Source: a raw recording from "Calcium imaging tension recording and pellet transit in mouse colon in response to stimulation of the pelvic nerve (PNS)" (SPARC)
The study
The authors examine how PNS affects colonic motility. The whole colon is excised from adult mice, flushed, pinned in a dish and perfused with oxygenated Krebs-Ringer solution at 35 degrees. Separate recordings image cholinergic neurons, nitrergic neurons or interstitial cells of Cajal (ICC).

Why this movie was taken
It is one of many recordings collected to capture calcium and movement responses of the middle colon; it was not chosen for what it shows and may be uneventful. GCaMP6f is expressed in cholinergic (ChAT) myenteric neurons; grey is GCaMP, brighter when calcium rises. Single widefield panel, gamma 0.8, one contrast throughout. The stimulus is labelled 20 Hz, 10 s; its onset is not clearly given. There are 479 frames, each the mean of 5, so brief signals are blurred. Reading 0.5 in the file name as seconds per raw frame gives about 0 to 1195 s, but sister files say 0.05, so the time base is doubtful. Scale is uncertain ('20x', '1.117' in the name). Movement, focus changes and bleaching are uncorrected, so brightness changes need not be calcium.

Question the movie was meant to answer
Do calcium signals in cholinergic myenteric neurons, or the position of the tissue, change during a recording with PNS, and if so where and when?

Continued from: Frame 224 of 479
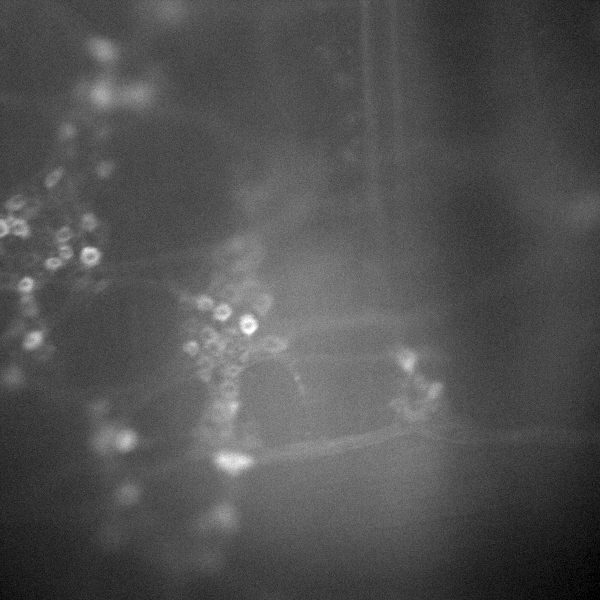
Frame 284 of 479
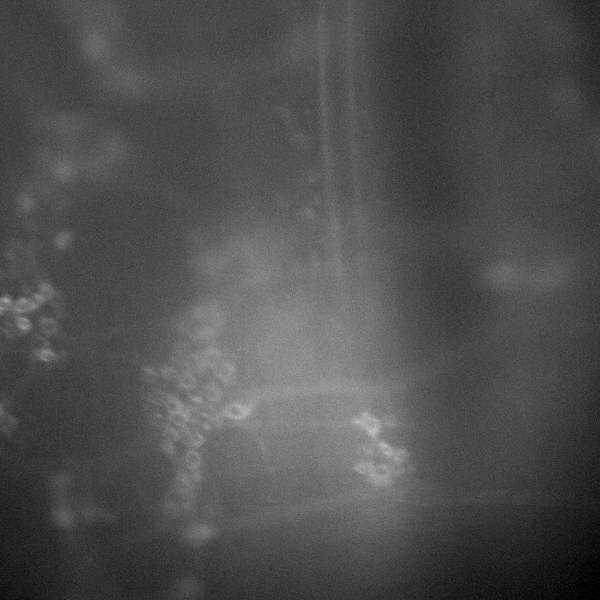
The second wave of cholinergic activity subsides in the main ganglia, but the small flanking cluster stays active longer. The intense upper soma of the densely packed ganglion persists briefly, then fades while surrounding rings remain resolvable, so its calcium probably fell. The looser ganglion's brightest neuron and the elongated neuron at the dense ganglion's lower end also decline, the latter after one more flare. In the flanking cluster, an outer soma flares first, then a lower one together with the upper soma. The upper soma glows longest, in several waves, and one of its strongest peaks comes just as an elongated cell on the dense ganglion's facing edge brightens. Strands span the space between them, so direct relay or shared input is plausible. Both then dim, though slight defocus contributes.

Meanwhile the wall swings back and forth sideways and shifts crosswise in two main steps, then holds its new crosswise position with little clear change in ganglion spacing. This looks like transport by muscle elsewhere, perhaps uneven circular contraction or twisting. Continued local activity after the main burst fits ongoing spontaneous motor patterning as well as delayed PNS effects.

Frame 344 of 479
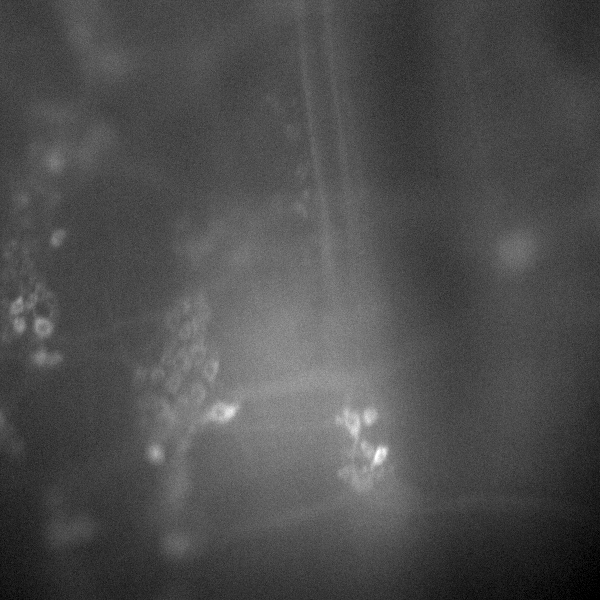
A third round of cholinergic activity begins, mostly as brief turns taken by single neurons. The elongated cell on the dense ganglion's facing edge, which had dimmed, brightens again in repeated waves, joined late by a pair on the ganglion's gap-facing upper edge while nearby rings stay modest, which favours calcium over focus. It has fallen to its dimmest by the time the wall has swung toward the looser ganglion and a little crosswise. This order is compatible with excitatory drive preceding movement, but the link is unproven.

During the excursion and return, different somata light up: first one low in the dense ganglion, then an upper ring that flares, fades and flares again. The small flanking cluster then reactivates from its upper outer soma to a lower one, while its lowest rings stay modest, and the elongated facing-edge cell re-fires with them and ends bright. Sharper focus contributes, but cannot explain this selectivity. The looser ganglion left the field and returned with bright cells, so their onset was missed.

The dense ganglion and flanking cluster part by about 4% at the far point of the swing and close again on the return, so the segment stretches a little while being carried, mostly by muscle elsewhere. Repeated bouts increasingly fit spontaneous motor patterning, without excluding PNS.

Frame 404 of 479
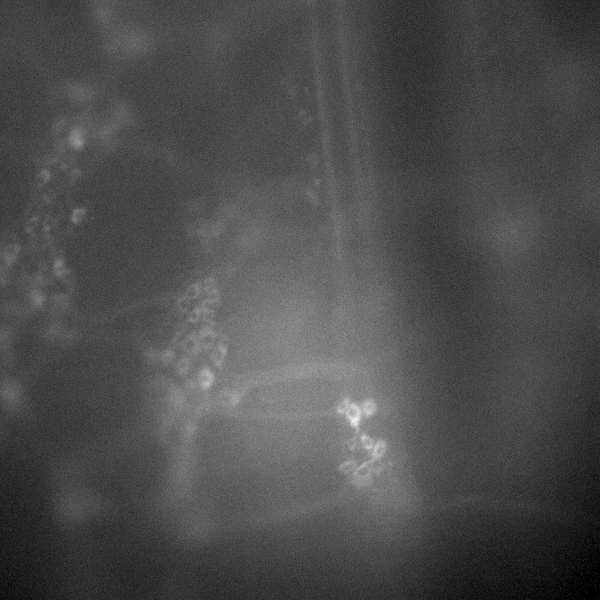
The third round of cholinergic activity continues as longer turns by a few neurons. In the small flanking cluster, the bright lower outer soma fades while small cells on the inner side of the upper group become the most intense in view, then decline over the following frames; the group's upper outer soma flickers afterwards. Lower rings stay resolvable and modest, which favours calcium over focus. An upper ring in the dense ganglion flares during the flanking burst. The elongated facing-edge neuron dims, brightens again as that burst falls, then fades; this shifting order fits recurrent shared input better than a fixed relay. Later, a soma beside it on the dense ganglion's outer side flares twice, each time for only a few frames, while the looser ganglion mostly blurs.

The wall makes a quick crosswise swing and back, moves toward the looser ganglion, returns past its start, then turns back. As the flanking burst dies away, the dense ganglion and flanking cluster draw about 5% closer, then regain most of that when the wall turns back, ending about 2% closer. Such a reversible change fits brief longitudinal shortening within the segment, elastic recoil or tilt. Recurring bouts still favour spontaneous patterning without excluding PNS.

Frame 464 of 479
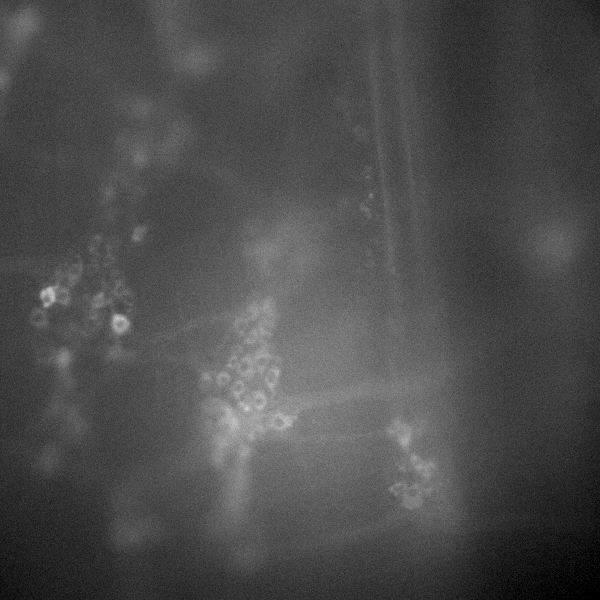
A few cholinergic neurons in all three ganglia keep firing in brief turns. In the flanking cluster, an upper and a lower outer soma glow together, then fall nearly to baseline. As they fall, a soma on the looser ganglion's far edge brightens. The flanking cells then re-fire, the lower outer one first and the upper one next, and dim again as the same far-edge neuron and another on the gap-facing edge become intense. The dense ganglion takes part too: the outer-side soma lit at the start subsides, then flares harder, and the elongated cell beside it fires at least four times, twice as a flanking soma fires and twice when that cluster is quiet or mixed. Neighbouring rings hardly change. Only its last stretch is quiet. Such overlapping turns fit intermittent shared input better than strict alternation.

The wall moves toward the flanking side, pauses, partly returns and advances again. The plexus shortens by about 6% on the first advance, regains it on the return and ends 2-3% shorter, so spacing follows position. That fits reversible longitudinal shortening, elastic recoil or tilt as the wall slides across a curved field. The looser ganglion is brightest near the outward positions, so stretch, focus or illumination could contribute there. Single cells diverging from resolvable neighbours still favour calcium. Slow spontaneous patterning is a sufficient explanation, and PNS is not implicated.

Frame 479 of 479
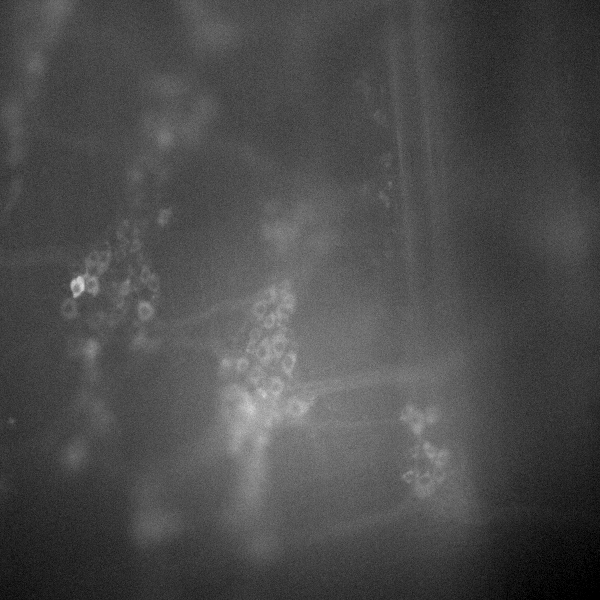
Brief flares in separate ganglia overlap again. In the looser ganglion, the far-edge neuron stays intense while the gap-facing one fades, re-brightens partway through and fades again. Around that rebound, an upper gap-facing soma in the same ganglion and outer somata in the flanking cluster flare, and one of these outlasts the other. Their shared timing fits intermittent input reaching different cells. The dense ganglion shows little selective firing, and softening of its lower cells suggests depth change.

The wall moves slowly toward the flanking side, then also crosswise. The flanking cluster nearly stops sideways while the looser ganglion keeps coming, so the plexus shortens by 4-5%. Longitudinal contraction within this segment is possible, but spacing changed the same way when the wall last slid in this direction, so recoil or tilt could account for it.

The recording ends with activity and movement unfinished. Both change repeatedly, and nothing in these last small bouts ties them to PNS rather than ongoing spontaneous activity.

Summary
Cholinergic myenteric neurons relay signals between ganglia and excite the muscle that moves the gut wall. The 0.05 s time base is very probably right: it makes this a 2-minute, 20 frame-per-second recording, as in the same preparation elsewhere (PMC11937701), and GCaMP6f flashes then halve in about 0.75 s rather than 7.5 s. Times below use it; at 0.5 s they would be ten times longer.

Before 30 s, single neurons flashed and the wall drifted, with a busier spell at about 16-28 s (frames 64-112). At 30.8 s (frame 124) a selective burst began within one frame and spread across separate ganglia. The wall lurched about 2 s later (frame 133), turned at 35 s (frame 142) and swept the other way until 42 s (frame 170), slowing from about frame 150. During that sweep the plexus lengthened by about 18% and narrowed crosswise by about 8%. Firing waned as the wall stopped. The wall swung back at 48-51 s (frames 193-204), and volleys shared across ganglia followed about 1.8 s apart, strongest at 54 s (frame 218). Small bouts of a few cells continued to 120 s (frame 479). The dense ganglion and flanking cluster ended near their starting positions, so the deformation was largely reversible.

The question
Calcium and tissue position both clearly change. Frames 124-164 show the strongest evidence: individual somata in the dense, looser and flanking ganglia brighten while resolvable neighbours do not. A second wave peaks at frames 203-225, and weaker bouts recur to the end. The wall drifts from the start, lurches at frame 133, reverses at 142, rests by 170 and returns by 204; later excursions are smaller.

The link to PNS is likely but not proven, because the movie carries no stimulus mark. Three things favour it for the main burst: its abrupt onset just after 30 s; the published response to 20 Hz PNS, with cholinergic calcium within 1 s and before movement (PMC11937701); and other PNS recordings of this dataset, four of five of which begin their first sustained large movement at about 30-38 s. Large spontaneous contractions come only about once in five minutes in that preparation, so chance coincidence is possible but unlikely. The activity before 30 s and the late bouts fit spontaneous firing, and focus affects many brightness changes.

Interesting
1. Abrupt, widespread recruitment preceded the lurch by about 2 s (frames 124-133). Excitatory motor output may have launched it, although contraction outside the field is possible. Confidence: high for the order, moderate for PNS as the source, low for the muscle involved. Test: log the trigger, compare PNS with sham trials, then block nicotinic receptors with hexamethonium. Dihydropyridines would be a poor paralytic here, because nifedipine also reduces cholinergic neuron responses (PMC11937701).

2. Neurons joined at different times during the contraction (frames 124-164), yet separate ganglia fired in shared volleys afterwards (frames 203-225). Early, middle and transient responders are known among these neurons (PMC11937701); common input may reach cells with different excitability. Confidence: fairly high for selectivity and for the volleys, low for wiring. Test: image unaveraged frames with motion correction and a calcium-insensitive reference, then identify responders by immunostaining.

3. The wall first moved one way, then swept back twice as far while lengthening along the gut and narrowing around it. This matches the published order of longitudinal then circular muscle activation (PMC11937701), but muscle is unlabelled here, and traction outlasted many calcium signals around frames 161-175. Confidence: high for the movement, moderate for circular shortening, since tilt contributes. Test: image muscle calcium with longitudinal and circular tension, and image nitrergic neurons.

